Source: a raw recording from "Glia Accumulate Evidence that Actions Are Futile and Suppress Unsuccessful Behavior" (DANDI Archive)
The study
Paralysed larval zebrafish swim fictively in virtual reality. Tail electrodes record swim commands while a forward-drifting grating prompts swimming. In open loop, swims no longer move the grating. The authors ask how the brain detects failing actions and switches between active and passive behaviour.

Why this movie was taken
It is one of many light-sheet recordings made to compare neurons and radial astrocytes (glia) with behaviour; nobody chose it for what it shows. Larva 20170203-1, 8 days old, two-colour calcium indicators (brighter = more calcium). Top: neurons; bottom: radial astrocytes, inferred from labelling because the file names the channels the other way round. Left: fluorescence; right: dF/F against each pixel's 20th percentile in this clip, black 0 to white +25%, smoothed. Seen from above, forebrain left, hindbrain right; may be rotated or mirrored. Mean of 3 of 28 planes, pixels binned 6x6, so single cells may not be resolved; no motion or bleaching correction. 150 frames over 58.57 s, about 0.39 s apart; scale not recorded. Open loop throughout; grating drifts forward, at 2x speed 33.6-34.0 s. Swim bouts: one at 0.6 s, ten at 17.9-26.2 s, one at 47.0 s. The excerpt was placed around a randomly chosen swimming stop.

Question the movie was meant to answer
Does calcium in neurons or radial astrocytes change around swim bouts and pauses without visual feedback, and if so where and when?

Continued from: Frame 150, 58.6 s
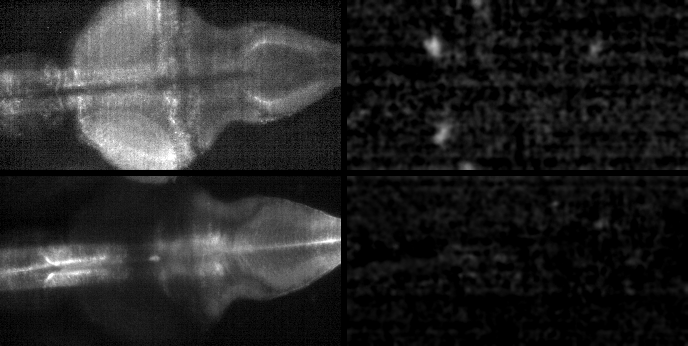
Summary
Forward drift normally drives swimming, and visual feedback adjusts it; here each swim failed to move the scene. Tectal neurons kept a visual clock. Front groups in both tecta fired as a pair about every 3.9 s (0.8, 4.7, 8.6, 12.6 s and on to 51.1, 55.0, 58.6 s), often with a weaker half-cycle burst, through swimming and pause alike. Activity along the outer edges ran from rear to front, as tail-to-head bars should on a retinotopic map. The 2x step added a separate burst at 34.2-34.6 s. A few deeper bursts (2-5, 23.6, 27.1 s) did not follow the clock and may be spontaneous.

Hindbrain neurons and astrocytes rose together during the ten-bout episode. Rear-flank astrocyte calcium climbed within 0.6 s of the first bout, peaked near 6% at 20.8 s, fluctuated around 2-4% and reached 4.5% at 26.3 s. It fell to about 1% by 28-32 s and faded over several more seconds. The lone bouts at 0.6 and 47.0 s evoked no such rise. Rear-forebrain spots were active in both channels during the episode. Otherwise astrocytes showed confined transients lasting about 2-11 s, some returning at the same site.

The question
Yes, in part. Calcium in hindbrain neurons (about 2-7%) and rear hindbrain astrocytes rose with the swimming episode and fell after it, neurons by about 28 s and astrocytes more slowly. The glial rise exceeds measured crosstalk many times and has the wrong pattern for a sideways shift; movement in depth is not excluded. It agrees with reports that open-loop swimming raises hindbrain astroglial calcium, which returns over tens of seconds (PMC12265949). Whether failure or effort drove it cannot be told without a closed-loop comparison, and one small episode is not proof of integration. No new glial rise marked the stop itself. Tectal front-pair bursts near bouts belong to the grating cycle.

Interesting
First, the tectal clock: the period is the same before and after the 2x step, and the timing fits best when 0.4 s at double speed moves it forward by about 0.4 s. A second larva of this dataset shows the same 3.9 s period under drift; a third shows a 2 s tectal rhythm while the grating drifts but not while it stands still. I am confident that the grating drives it, less so that light and dark edges cause the half-cycle. Changing drift speed, or showing single edges, would test this.

Second, the two lone bouts fell at nearly the same point in the cycle, so a passing bar may help trigger swims. Two events give low confidence; many more bouts aligned to grating position would decide.

Third, radial astrocytes produce local transients without matching neuronal signal, repeating at fixed sites (6.3 and 31.4 s; 12.6 and 23.6 s), one beginning at the forebrain edge at 42.5 s. I am fairly sure they are local and slow, but not of their source. Sparse labelling at cellular resolution, with neuronal firing or store release blocked, would help.

